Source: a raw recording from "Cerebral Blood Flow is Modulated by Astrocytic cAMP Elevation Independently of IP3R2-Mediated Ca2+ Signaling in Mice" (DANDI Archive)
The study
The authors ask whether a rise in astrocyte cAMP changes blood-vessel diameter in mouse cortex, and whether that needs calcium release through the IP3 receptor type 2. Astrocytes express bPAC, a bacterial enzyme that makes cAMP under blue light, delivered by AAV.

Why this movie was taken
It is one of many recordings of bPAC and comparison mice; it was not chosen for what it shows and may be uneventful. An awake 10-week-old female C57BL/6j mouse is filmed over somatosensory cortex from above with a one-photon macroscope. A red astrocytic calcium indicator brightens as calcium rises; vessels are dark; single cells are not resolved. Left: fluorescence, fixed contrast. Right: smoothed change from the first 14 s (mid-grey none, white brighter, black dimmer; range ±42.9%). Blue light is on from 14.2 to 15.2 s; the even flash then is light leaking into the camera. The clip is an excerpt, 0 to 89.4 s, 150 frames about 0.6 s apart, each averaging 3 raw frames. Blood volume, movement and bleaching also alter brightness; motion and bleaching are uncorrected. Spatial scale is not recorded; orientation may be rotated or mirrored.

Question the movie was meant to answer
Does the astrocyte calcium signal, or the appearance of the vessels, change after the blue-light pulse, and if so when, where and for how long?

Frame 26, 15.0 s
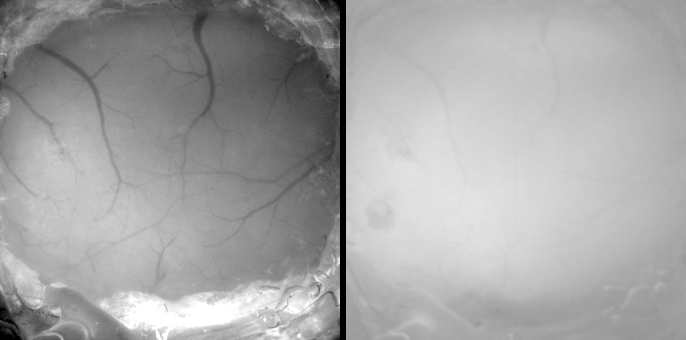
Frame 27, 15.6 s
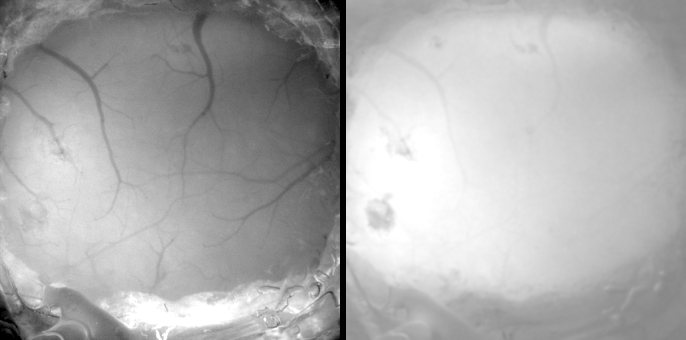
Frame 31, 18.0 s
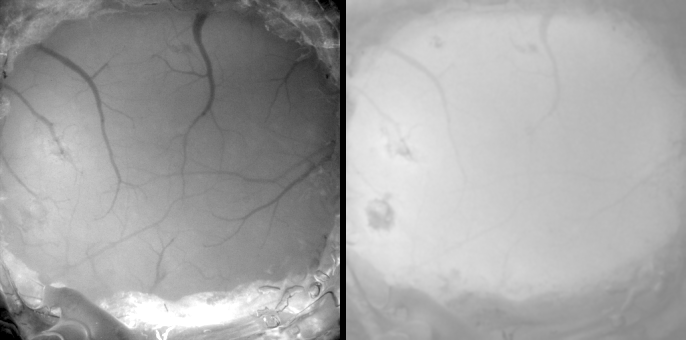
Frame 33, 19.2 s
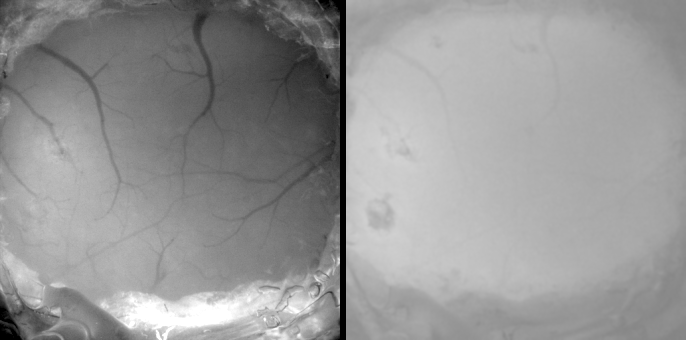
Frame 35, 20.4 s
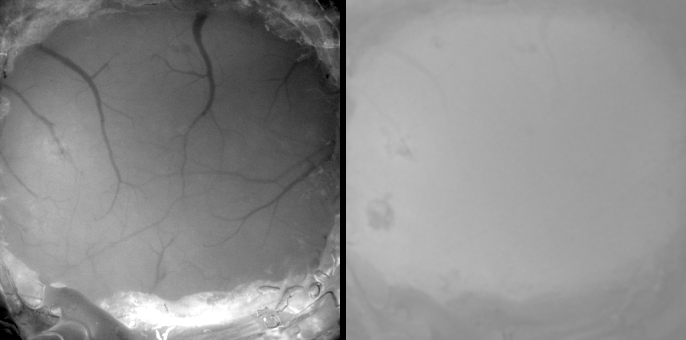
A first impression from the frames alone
Sharply bounded tissue islands that under-respond in the light response and in the later rises. Seen: both islands stand out dark in the change map from 15.0 s, keep the same outline through later crests (for example 35.4, 51.0 and 60.0 s) and fade when the surrounding cortex is at rest. The larger one has lobes, a paler pocket inside and a small appendage, so it is not a simple spot. My earlier measurements put its change at 70-75% of its neighbours', with an absolute gain also 10-20% lower, although it is slightly brighter at rest. Inference: this could be a territory of damaged, reactive, overexpressing or calcium-saturated astrocytes. Because it also under-responds to events without light, low bPAC alone does not explain it.

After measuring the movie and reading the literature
Weak-response patches may be specks over the brain
Three ragged patches in one mouse brighten about 15-25% less than the cortex around them, before and after the light pulse and with no detectable delay, which fits a fixed optical veil or a small scar better than astrocytes with altered signalling.

The tests that would settle this, depth-resolved imaging and histology, cannot be run on these files, and the strongest optical clue repeats poorly.

When astrocyte calcium rises over this cortex, three ragged patches stay darker in the change map. They are real: the large island rises by 0.76, the vessel island by 0.81 and a third by 0.83 of their surroundings at the light peak. None of 400 island-shaped patches elsewhere reached the large island's deficit. Clipping and movement do not explain them. All three recur in 3 of 3 recordings of this mouse, and in neither of two readable bPAC mice; the control mouse could not be compared. One animal carries the whole finding.

The patches do not behave like cells with a different response to cAMP. The deficit is already present before the pulse (slopes 0.776, 0.833, 0.832) and persists in later events, so low bPAC alone is not the cause. The large island follows its surroundings without detectable lag. Its gain is about 0.78 in three recordings whose resting brightness differs by 60%, and there is no consistent flattening as saturation would give. Dimmed tissue light plus a roughly constant glow also explains why it is 5% brighter than its surroundings at rest here and 3% darker in the brightest recording. The fit is not perfect: it sits 64 and 135 raw units above the main-movie line in the repeats, and pre-pulse slopes fall to 0.706 there.

Two clues point above the cortex. In the main movie all three patches are brighter than their rings in the blue leak, beyond every null placement. In the repeats, 0 of 6 patch-recordings pass that test, though the large island comes close. At the large island's appendage a bright fleck interrupts a dark vessel in all three recordings, which a diving vessel could mimic.

My reading, an inference, is a veil of scattering or glowing material such as bone, dura or adhesive (about 50%). A small superficial scar or injection lesion is the main rival (about 30%); it gives the same brightness line, the brightest indicator surrounds the vessel island, and gliosis near AAV injections is known. Which one is true is untested, so the first reader's tissue-damage idea is neither supported nor excluded; saturation is unlikely.

The record says most imaging was through thinned skull. The nearest paper opened, PMC13336979, describes signal loss from regrowing skull and scatter from dural cells. The source paper itself was not found. The practical message is modest: in this mouse, fixed patches of reduced gain should be masked before mapping percentage change.

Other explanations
1. A superficial scar, old bleed or AAV/needle lesion with fewer indicator-bearing astrocytes and more scatter or autofluorescence: about 30%. For: rest level and response fall off away from the vessel island; gliosis is reported near AAV injection sites in PMC10944330; it gives the same straight line. Against: uneven illumination or thinning gives the same fall-off; delivery route not in the record; no histology.
2. Locally low indicator expression with normal calcium and static background: about 13%. It fits the gain; it does not by itself predict the leak excess in the main movie.
3. Calcium or indicator saturation: 2%. It predicts flattening at high brightness. In the main movie there is slight flattening for the small patches (0.829 to 0.807; 0.837 to 0.814) and none for the large one (0.770 to 0.775); in the repeats the two named islands steepen instead. The peak-and-decay slope is a little below the late one (0.747 v 0.787).
4. Low bPAC only: 1%. The same deficit exists before the pulse, which removes the worry that later events still carry cAMP from this pulse; earlier pulses in the session are not excluded.
5. Astrocytes with altered calcium physiology: 4%. No lag or event dependence found in the large island.

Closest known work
Nearest: PMC13336979 (opened, passages). Same: transcranial mouse windows lose fluorescence through skull regrowth, and cells in the dura add scatter. Differs: multiphoton imaging over weeks, no fixed patches in a calcium change map. Left as new: only these patches in this recording, not a new phenomenon.
PMC13012183 (opened, passages). Same: glue-treated skull windows clear heterogeneously, with areas lost to artefact. Differs: intrinsic and speckle imaging.
PMC4245213 (opened, passages). Same: skull scatter limits signal. Differs: OCT angiography.
PMC10487464 (opened, passages). Same: macroscope imaging through thinned skull with blue LED. Differs: Opto-Gq mice, plasma label.
PMC10944330 (opened, passages). Supports the lesion rival: gliosis near AAV injection sites. Differs: neuronal vector, histology.

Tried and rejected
Left-panel clipping: none in the main-movie centre; it makes a large false dark zone in rec_16130053 and rec_16130129, so right-panel change or unclipped frames were used there. Movement: too small. Lag: none in the large island. Saturation: no consistent flattening. Leak excess as a repeatable marker: failed in the repeats. Window-wide leak/gain link: absent. Edge sharpness as a depth test: inconclusive. Possible fourth patch at upper left: mask misplaced, not used.
Processing: 3-frame averaging, resizing, 8-bit contrast and smoothing act alike everywhere, so I do not expect them to draw patches that recur at the same place in 3 recordings. A ratio map does turn static added light into a dark patch, but the absolute change is also low. Averaging mixes leak with the start of the calcium rise in frame 25, which could weaken the leak test. Only raw frames 255-704 of 1600 were seen, and raw units are rebuilt from caption limits with an unknown camera pedestal.

